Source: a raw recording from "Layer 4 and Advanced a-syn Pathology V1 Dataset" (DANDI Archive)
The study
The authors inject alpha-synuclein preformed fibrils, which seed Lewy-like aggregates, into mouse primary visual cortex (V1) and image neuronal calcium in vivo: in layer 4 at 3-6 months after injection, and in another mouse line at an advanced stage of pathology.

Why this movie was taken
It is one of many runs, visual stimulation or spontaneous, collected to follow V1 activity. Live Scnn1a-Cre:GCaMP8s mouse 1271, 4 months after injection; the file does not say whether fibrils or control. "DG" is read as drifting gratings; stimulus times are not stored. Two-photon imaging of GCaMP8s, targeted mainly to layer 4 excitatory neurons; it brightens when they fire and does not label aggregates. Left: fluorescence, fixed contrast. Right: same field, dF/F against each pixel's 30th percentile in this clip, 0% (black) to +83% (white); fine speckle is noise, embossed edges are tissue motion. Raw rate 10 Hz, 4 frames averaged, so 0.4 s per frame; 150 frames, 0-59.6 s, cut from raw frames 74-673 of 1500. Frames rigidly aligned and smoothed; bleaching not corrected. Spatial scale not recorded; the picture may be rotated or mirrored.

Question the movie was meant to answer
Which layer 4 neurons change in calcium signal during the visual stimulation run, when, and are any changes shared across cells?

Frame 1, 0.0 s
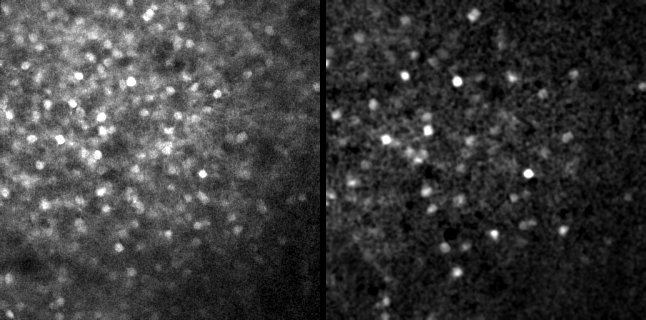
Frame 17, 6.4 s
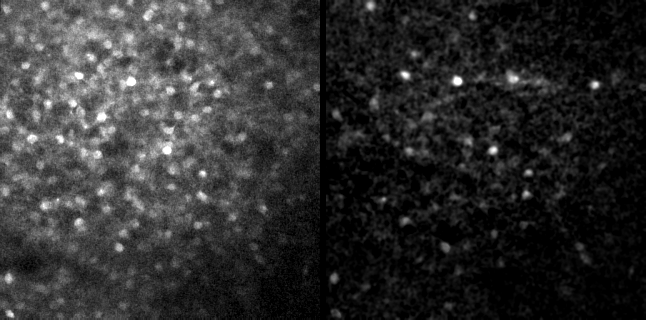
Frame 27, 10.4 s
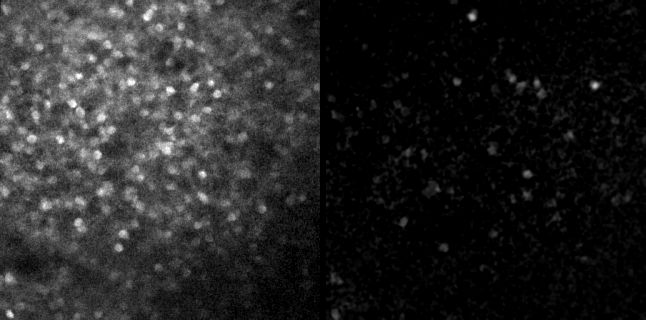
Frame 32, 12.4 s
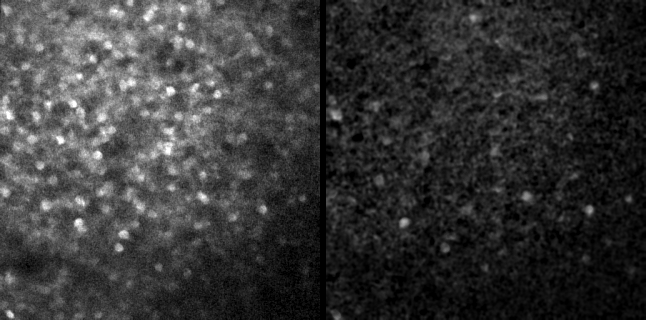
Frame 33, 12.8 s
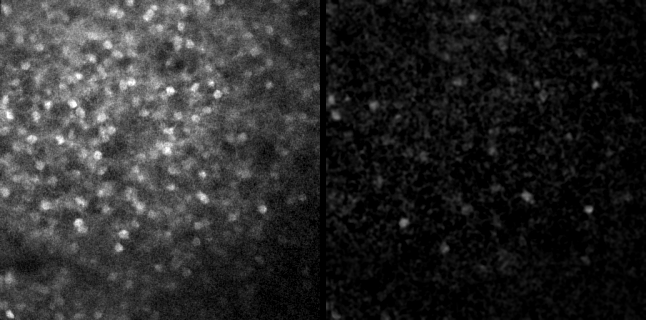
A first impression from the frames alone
Nearby neurons appear as dark holes when opposing cells are active, suggesting two mutually exclusive groups. Seen: the mid-field soma of 29-42 s is a soma-sized dark spot at 0-4.8 s, while the dominant neuron and the opening set are bright. The upper-mid neuron that peaks at 42.4 s is dark at 1.6 s and again at 57.6-58.0 s, both times with the dominant neuron active. Conversely, at 41.2 s a dark spot lies at about the dominant neuron's position while the other two are raised. The notes mention some dark spots but do not match them to these opposing cells. Most inactive somata do not turn into holes, so this looks selective. Inference: the groups may prefer different gratings or states, with inhibition lowering the resting calcium of the unpreferred group. A soma that simply does not share a neuropil rise, or that shifts in depth, would also look dark.

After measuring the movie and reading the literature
Dark cell holes mostly come from baseline choice
The dark spots are real on the display, but in this one-minute clip they are better explained by a reference level set while a cell was active, or by surroundings that brighten around a quiet cell, and two of the three supposedly opposed cells switch on together once.

Tests that cannot be run come first: stimulus times are absent, no depth stack exists, and cells were not matched across runs, so tuning, axial drift and persistence are untested. One proposed refuting test, shifted negative correlations, came out for the reader.

The dark spots exist in 3 of 3 named cells. M, the cell dominating 29-42 s, is a hole at 0-4.8 s; U at 1.6 and 57.6-58 s; D at 41.2 s.

Raw fluorescence changes M's meaning. M is active for most of the minute, so its 30th-percentile baseline (138) is well above its quiet level near 100. At the start it is quiet, 103, and it is equally low, 101, in four frames at 6.8-8.0 s after D has fallen. U and D differ: raw dips of about 9%, 1.3-1.7 SD, while neuropil is raised. They look dark largely because they do not share a field-wide rise; a small true drop cannot be excluded.

Mutual exclusion fails for M and D in 1 of 2 D episodes: at 50.8 s both step up in the same 0.4 s frame, with 21 of 285 cells. U stays inactive in both D episodes, which is opposed timing but not suppression.

At population level, 71 of 285 cells show a hole; 42 mostly in D-on time, 29 in D-off. Neuropil was raised in 67 of 71 and made up over half the contrast in 49. After accounting for neuropil, D does not predict holes (shift p 0.21). Only 2 of 285 cells reach a raw floor more than 5% lower in D-on than in D-off, and none more than 20%, whereas shifted episodes give 43 on average. Hole depth follows baseline inflation, r 0.81, and 0.76-0.86 in five of five other movies.

Against this reading: M's D-on floor is 20% below its usual D-off floor, 25 of 71 hole cells are over 5% below their own baseline, holes are commoner when D is on and neuropil is high (7.3 against 1.7), the neuropil relation is as weak as 0.14 in one movie, and strongly negative pairs exceed shifts, 4.0% against 0.7% after regression. Positive pairs exceed shifts as well and loadings form a continuum, which fits shared slow structure rather than two groups. Injected 20% dips were found in 37-39 of 40 cells, 10% dips in 6-14.

Percentile baselining and clipping of a 60 s excerpt can produce M's hole. No source paper was found. Inactivation alongside active ensembles in V1 is already reported (PMC11015011); nothing new remains here.

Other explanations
1. Two exclusive groups with suppression below rest (about 4%). For: negative pairs (r < -0.4) 12-14% against 6% shifted, and 4.0% against 0.7% after removing neuropil components and drift, so the reader's shift test came out in its favour. Against: positive pairs exceed shifts too (15.1 against 7.5%; 5.0 against 1.0%), PC1 loadings are not clearly bimodal (0.54-0.56; uniform 0.555), and regression favours negative values (inference). Named pairs: D-M -0.50 (shift p 0.18), D-U -0.49 (p 0.07), M-U +0.56, highest of all shifts. Injected 20% dips found in 37-39 of 40 cells, 10% in 6-14, 5% in 0-1: dips under about 10% are open.
2. Different tuning or state preference without suppression: compatible with the main reading, untestable because stimulus times are not stored.
3. Motion (about 6%): lateral residual at most 0.5 px, template correlation 0.92-0.96, trace-shift correlations within 0.3. Axial drift needs a stack, which is not available: untested.
4. Noise: under 1% for M; a real share of the short U and D raw dips.

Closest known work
- Nearest: PMC11015011 (passages opened), 'Stimulus encoding by specific inactivation of cortical neurons'. Same: in V1 two-photon data, some cells are inactivated while others are coactive. Differs: known stimuli, neuropil-filtered signals, many ensemble events in 12 mice. Nothing is left as new here: one clip, unknown stimuli, no demonstrated inactivation.
- PMC5519560 (passages opened): grating-driven neuropil and its correction at the soma; layer 2/3, OGB/GCaMP6s. The passages read do not discuss dark holes.
- PMC8643497 (passages opened): cortical imaging in a fibril model with local baseline and neuropil correction; my search words turned up no opposed-cell result.
- PMC5823956 (search entry only): neuropil decontamination.
- PMC12395282 (search entry only): baseline error giving false deactivations in fPET.

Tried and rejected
- Soma/neuropil contrast as proof of suppression: it falls whenever neuropil rises.
- Excess negative pairs as proof of two groups: non-specific; it appears in five of six movies by plain subtraction in a check or 14 and in all six after regression, but in 9104 plain subtraction gives 1.7% against 2.5% shifted.
- A 5th-percentile baseline as independent proof: partly circular, so the D-on/D-off floor test was added.
- First segmentation put D 3-4 px off; named cells were remeasured at refined centres.
- Not run: axial stack, stimulus alignment, cell matching across runs; the data do not allow them.
- Processing: 30th-percentile baselining and clipping at 0 (black) of this 60 s excerpt can produce or exaggerate M's hole; a longer excerpt would change its baseline. Four-frame averaging and rigid alignment would not create a soma-sized hole but hide fast or axial events. Saturation (D 10%, M 14% of soma samples) lowers peaks, not dark values. Raw values were inverted from the stated contrast and gamma.

